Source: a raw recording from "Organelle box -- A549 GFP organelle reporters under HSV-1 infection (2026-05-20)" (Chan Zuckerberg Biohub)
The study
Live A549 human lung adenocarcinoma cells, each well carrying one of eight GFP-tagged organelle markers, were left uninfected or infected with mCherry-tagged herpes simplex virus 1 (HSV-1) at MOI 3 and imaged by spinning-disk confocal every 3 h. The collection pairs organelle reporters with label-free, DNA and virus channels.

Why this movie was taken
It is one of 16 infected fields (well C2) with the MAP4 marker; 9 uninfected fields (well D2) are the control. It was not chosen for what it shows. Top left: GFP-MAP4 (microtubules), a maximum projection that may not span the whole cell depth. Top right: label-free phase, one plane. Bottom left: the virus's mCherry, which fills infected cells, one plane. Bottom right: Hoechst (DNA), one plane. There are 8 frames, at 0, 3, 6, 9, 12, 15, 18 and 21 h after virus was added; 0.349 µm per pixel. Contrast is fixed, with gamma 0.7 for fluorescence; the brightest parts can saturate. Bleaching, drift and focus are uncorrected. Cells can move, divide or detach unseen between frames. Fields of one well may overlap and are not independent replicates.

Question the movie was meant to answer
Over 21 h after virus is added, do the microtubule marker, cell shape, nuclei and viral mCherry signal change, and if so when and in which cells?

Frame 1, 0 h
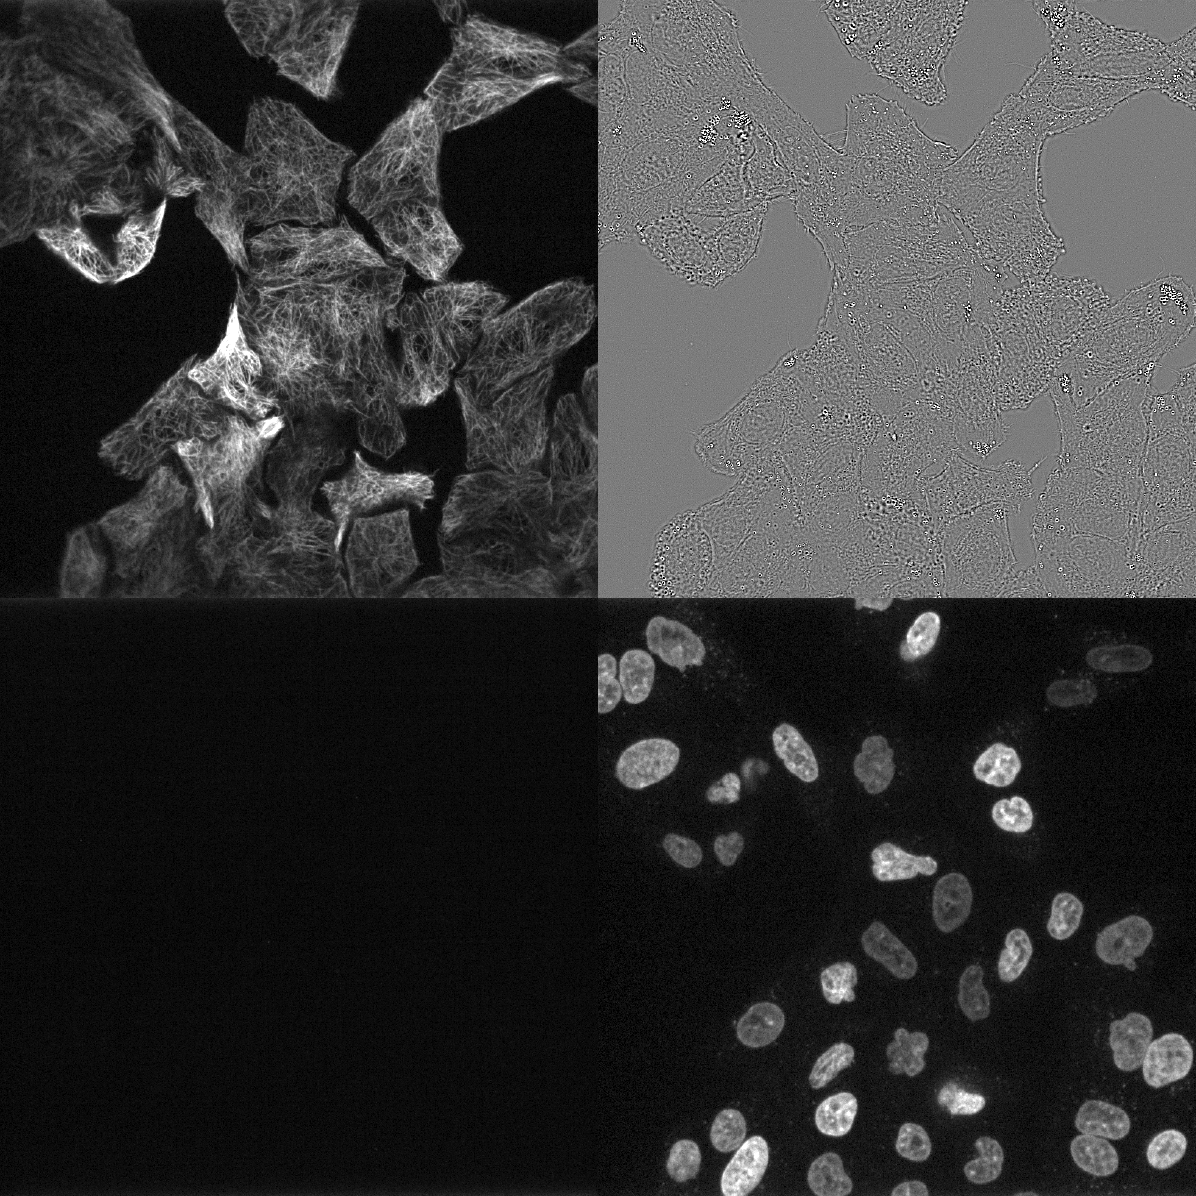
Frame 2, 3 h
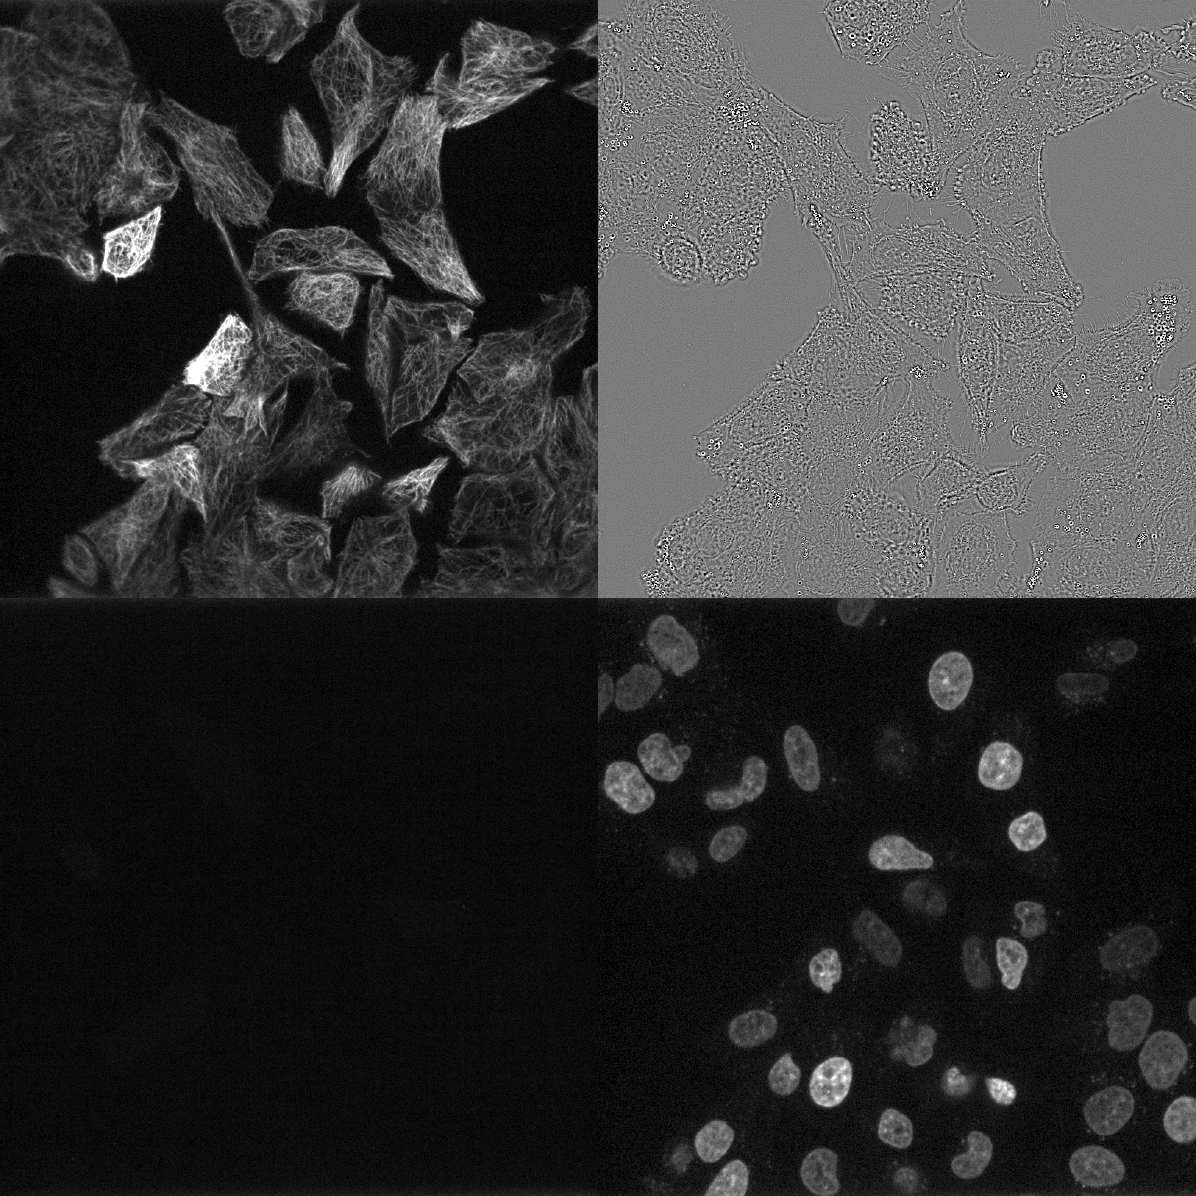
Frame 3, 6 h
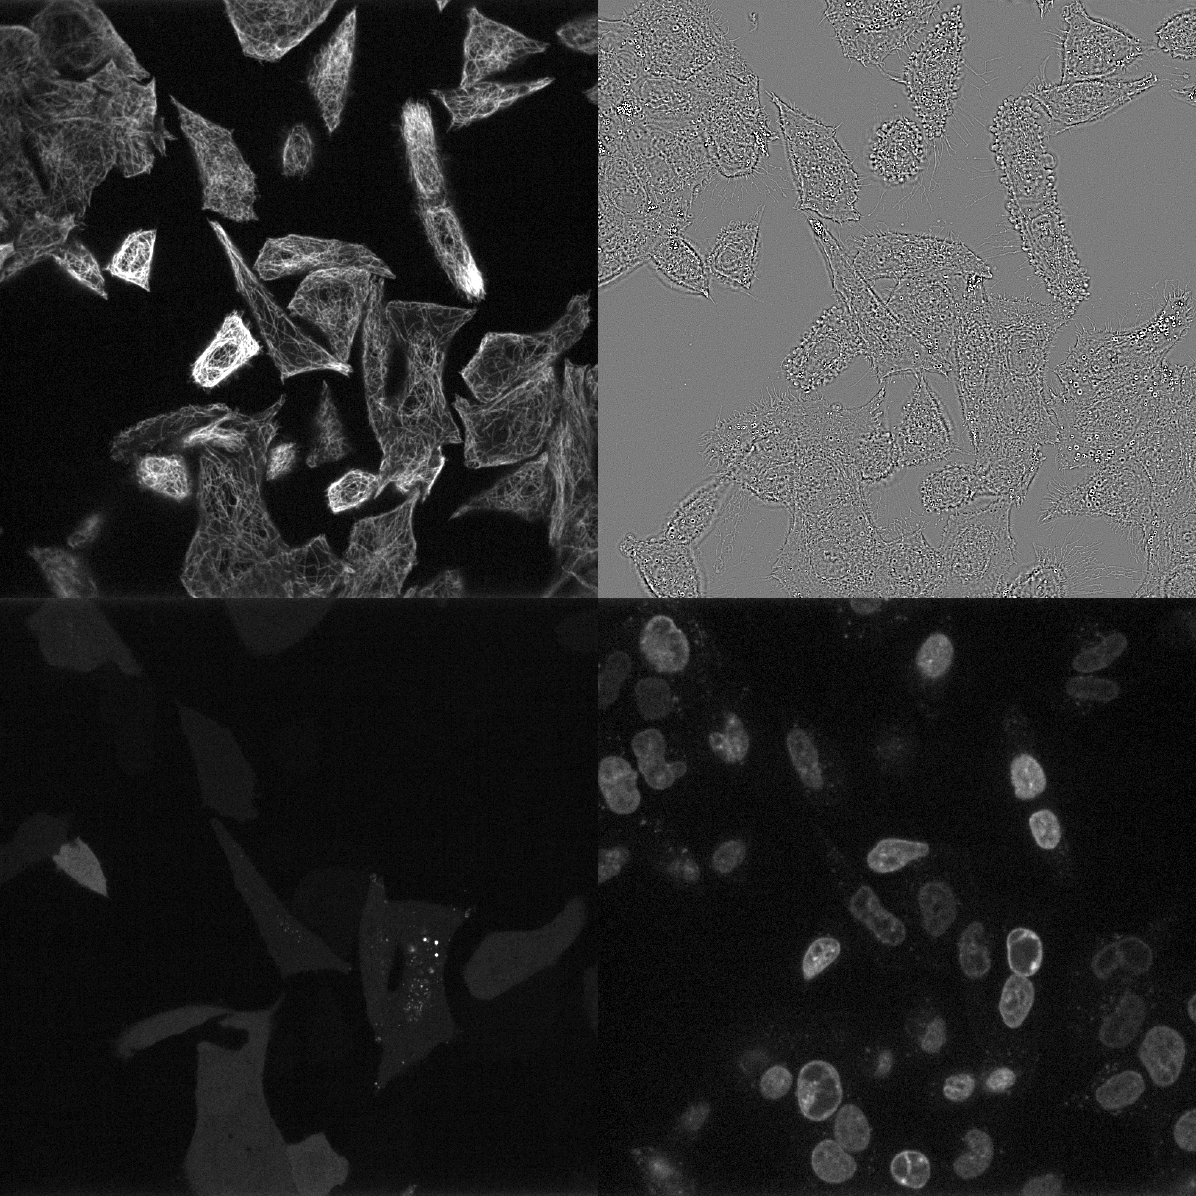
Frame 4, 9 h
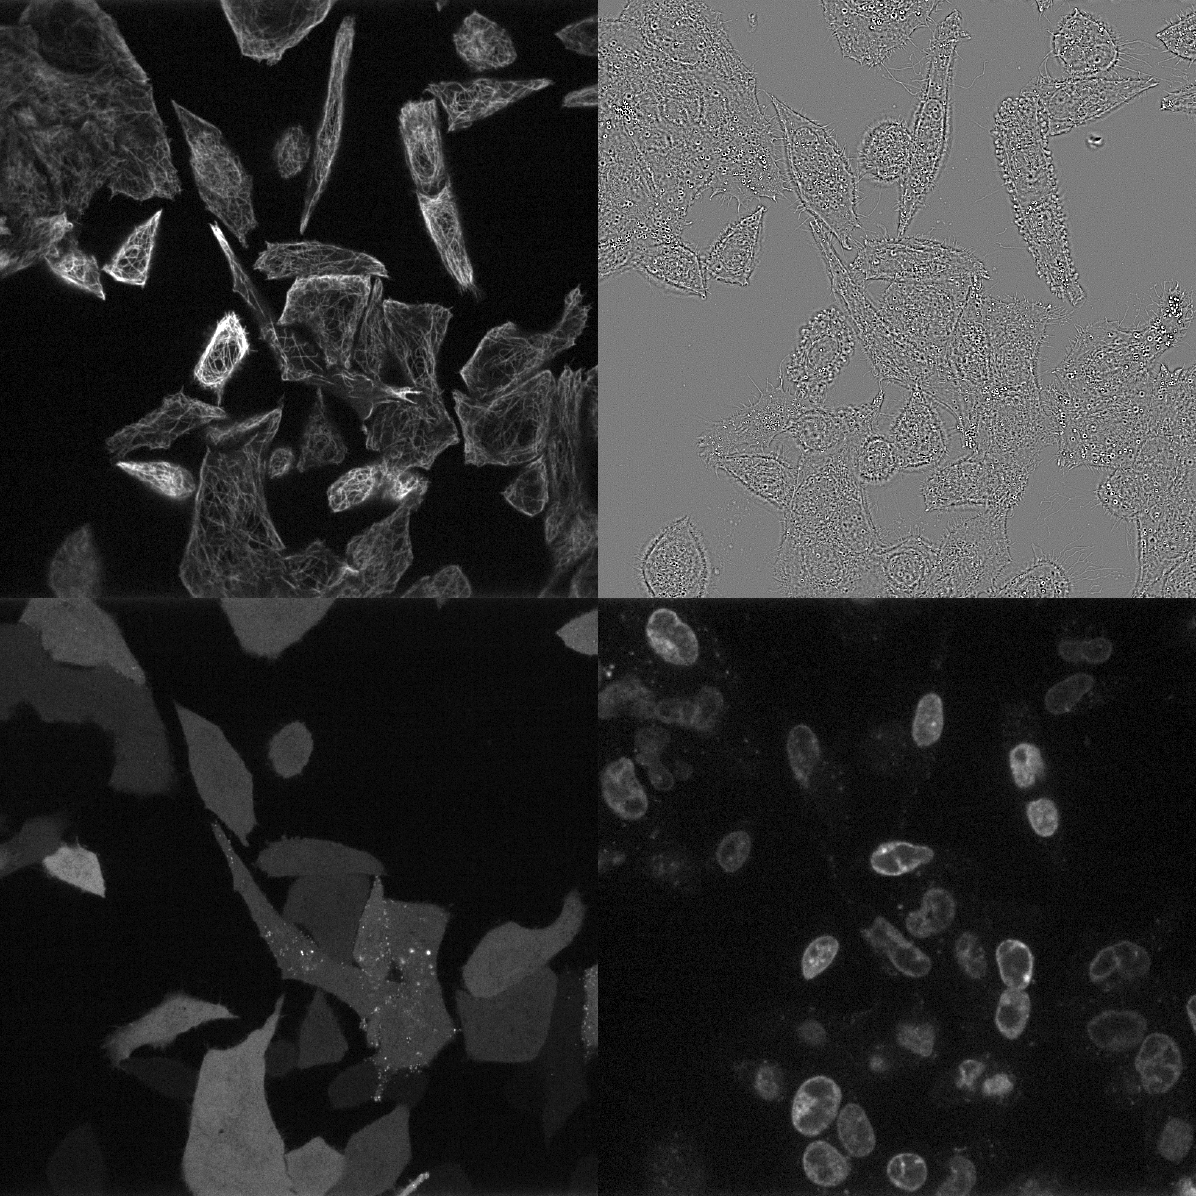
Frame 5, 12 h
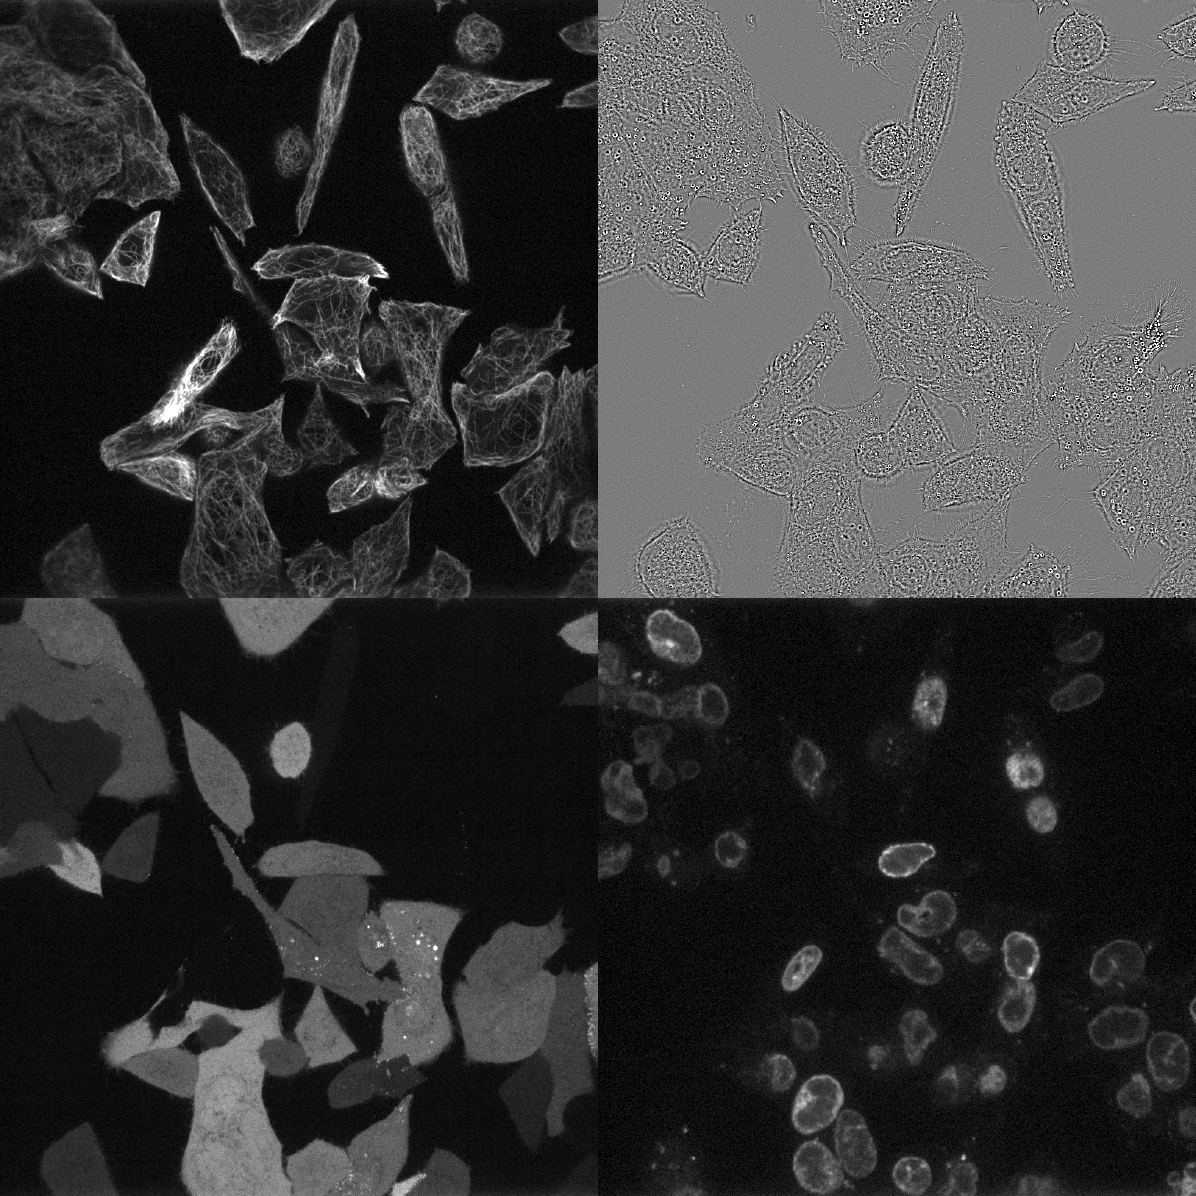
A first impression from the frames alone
Cells with the most GFP-MAP4 tend to be the last to switch on viral mCherry. Seen: the late starters include much of the MAP4-bright group. The MAP4-brightest cell has at most a trace of mCherry at 12 h and is faint at 15 h. The left angular cell is clear only at 12 h, although it touches one of the earliest positive cells. The pair, very bright in MAP4 at 6 h, is the latest of all, and its upper cell stays without clear signal. Early starters such as the large lower-left cell carry moderate MAP4. Established: capsids need dynein and microtubules to reach the nucleus, and excess MAP4 can slow motor-driven transport in other cells. Inference: marker dose could delay genome delivery, so the reporter would perturb the infection it is used to watch. Cell thickness would raise both signals, so it does not easily explain bright MAP4 with dim mCherry. Small size, isolation, cell-cycle state or chance remain alternatives, and the upper-right latecomers are not especially MAP4-bright.

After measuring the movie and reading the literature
Bright microtubule marker only weakly predicts later infection
In four fields of one well, cells that glow brightest with the microtubule marker tend only slightly to show viral signal later (9 of the 20 late starters were in the brightest quarter at 3 h, but 3 of 18 at 0 h), and nothing here shows that the marker itself slows the virus.

Tests that would decide the mechanism (other markers and wells, cell thickness, marker titration, capsids) could not be run. What follows concerns an association in four fields of one well.

The first reader saw that cells brightest in GFP-MAP4 were among the last to show viral mCherry. The individual timings are largely right: the brightest cell crosses threshold at about 15 h, the left angular cell at about 10 h, the lower cell of the pair at about 18 h and its partner never (17, 27). The brightness side is less secure. The pair ranks only 11th-13th in MAP4 at 0-3 h, the spindle is mid-range, and the earliest cell in the field is itself fourth brightest at 0 h (27). Two late upper-right cells, however, are brighter than the reader thought.

Across tracked cells the trend is weak: within-field rank r=0.28 at 3 h (n=137) and 0.20 at 0 h, before any mCherry (n=126); for whole-cell MAP4, 0.31 and 0.25 (35). By 3 h brightness, 9 of 35 top-quartile cells start after 12 h, against 9 of 69 and 2 of 33 in the middle and bottom groups. By 0 h brightness the counts are 3 of 33, 13 of 63 and 2 of 30 (27). So 'the brightest are the last' has some support at 3 h and none at 0 h. Dim cells at 3 h more often start by 6.5 h (16 of 33 against 6 of 35) (27).

Several results go against a dose effect. Among neighbours the brighter is later in 34 of 59 pairs at 0 h and 35 of 68 at 3 h (27). Estimated total MAP4 at 0 h is unrelated to onset when pooled (0.04) (21). Nuclear Hoechst predicts onset equally well (21). Others go against my reading: the trend survives rough covariates and field position (21, 27), whole-cell MAP4 at 0 h stays above zero without the main movie (0.25, CI 0.06-0.43) (35), and total MAP4 at 0 h correlates in the main movie with uncertain tracks dropped (0.43) (21).

Image handling could contribute. The GFP panel is a maximum projection that may miss part of the cell, so thickness, focus or narrowing could alter brightness; gamma was undone and saturation is slight (9). Early infection may also change the 3 h image.

The record has no paper (8). The nearest study opened tagged 400 host proteins in HSV-1-infected cells; most of the 115 plotted were slightly lower in cells that went on to express viral genes, and cell cycle, density and motility carried the prediction (37, 39). A weak link for one more tagged protein is what one would expect (inference).

A weak association is seen; its cause is untested, and the transport mechanism is unsupported but not excluded.

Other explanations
Contributor figures overlap and do not sum to 100%.

1. GFP-MAP4 dose slows capsid transport and delays onset (about 10%). For: a weak trend at 0 h, before mCherry, that survives rough covariates (21, 35); 9/35 of the brightest against 2/33 of the dimmest at 3 h start after 12 h (27); total MAP4 at 0 h correlates in the main movie with uncertain tracks dropped (21). Against: near-chance neighbour pairs, no pooled effect of total MAP4 at 0 h, bright cells that start at 3.6-6.3 h, 0/24 late starters among the brightest 0 h cells of the other fields (21, 27). Not tested: capsids, titration, other markers.

2. Early infection changes the 3 h image (about 40% as a contributor). For: MAP4 and Hoechst both correlate better at 3 h than 0 h; the 0-3 h change in Hoechst goes with onset (0.24); in cells starting after 6 h the perinuclear 3 h link is 0.12 (35). Against: the whole-cell 3 h link stays at 0.23 in those cells, and the 0 h links stay at 0.19-0.23 (35); the 0-3 h change in MAP4 is weakly related (0.14, p=0.11) (21).

3. Thickness, focus or narrowing raises MAP4 in a maximum projection that may miss part of the cell (about 30% as a contributor). For: the pair looks brightest at 6 h, when narrow (2); uninfected GFP brightness follows focus (9, 14). Against: rough cell area does not explain the trend (21). Thickness not measurable.

4. Cell cycle, density, virus dose. Published predictors (39). Total Hoechst predicts onset at 3 h (0.35), less at 0 h (0.19) (21); local cover has no effect (0.05) (17). Cell cycle not tested directly.

5. Chance plus clustering within one well (about 15% for the pooled 0 h trend).

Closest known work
Nearest: PMC5676043 (opened: passages and 12,000 characters, 37, 39), Drayman 2017: 400 YFP-tagged host proteins in single H1299 cells infected with HSV-1. Same: tagged-protein level at time zero against viral reporter expression. Most of the 115 clones plotted had a repeatable small negative effect (<20%); only RFX7 and geminin stood out, as cell-cycle markers; density and motility also predicted. Differs: another cell line; success rather than onset time is the main outcome; MAP4 did not appear in the passages returned. Left as new: only that GFP-MAP4 in A549 shows a weak link with onset time.

PMC5671993 (opened, passages, 22), Ralph 2017: mCherry HSV-1 onset varies by more than 3 h between cells; synchronised nuclear entry did not improve synchrony, and the authors place the major variation inside the nucleus. No microtubule marker in the passages.

PMC10374626 (opened, passages, 23), Pietilä 2023: cell state predicts HSV-1 infection; G1 cells less often infected, attributed to size. Fixed cells; no MAP4 result seen. Here larger rough cell area went weakly with later onset, the opposite direction.

PMC3229508 (opened, passages, 34): MAP4 overexpression increases microtubule networks and DYNLT1 in HeLa cells. No virus.

PMC2900298 (opened, passages, 33): abstract reports HSV-1 capsids binding dynein and kinesin-1 (29); the passage search showed nothing on MAP4.

PMC6570482 (opened, passages, 30): HSV-1 heterogeneity; passages not informative here.

PMC3401105 (not opened; abstract only, 38): microtubule stabilisation interferes with influenza replication in one cell line. Different virus, drugs.

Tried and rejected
- Dropping uncertain tracks: pooled values similar (0.27 at 3 h, 0.20 at 0 h); the other three fields lose significance for perinuclear MAP4 (0.21, p=0.067; 0.15, p=0.21) but not for whole-cell MAP4 at 3 h (0.27, p=0.018) (17).
- Nuclear area, rough cell area, local cover and field position as confounders: none removes the trend (21, 27). Whole-cell MAP4 at 3 h after covariates is stronger (0.37) (21).
- Onset threshold 20-60: pooled 3 h link 0.29-0.32; 0 h link 0.21-0.22, falling to 0.15 at 60 (27).
- Total MAP4 as dose: 0.31 at 3 h, 0.04 at 0 h; main movie with uncertain tracks dropped 0.45 and 0.43 (21).
- Small size or isolation as the cause of lateness: bigger is weakly later (0.19), local cover 0.05 (17).
- Uninfected movies: not usable for onset (9, 14, 36).
- An earlier wording, that no late starter is among the brightest cells of the other fields, holds only at 0 h and was narrowed.
Limits: rough cell outlines, tracking errors in crowded regions, lost cells, 3 h sampling, one well, 4 of 16 fields.

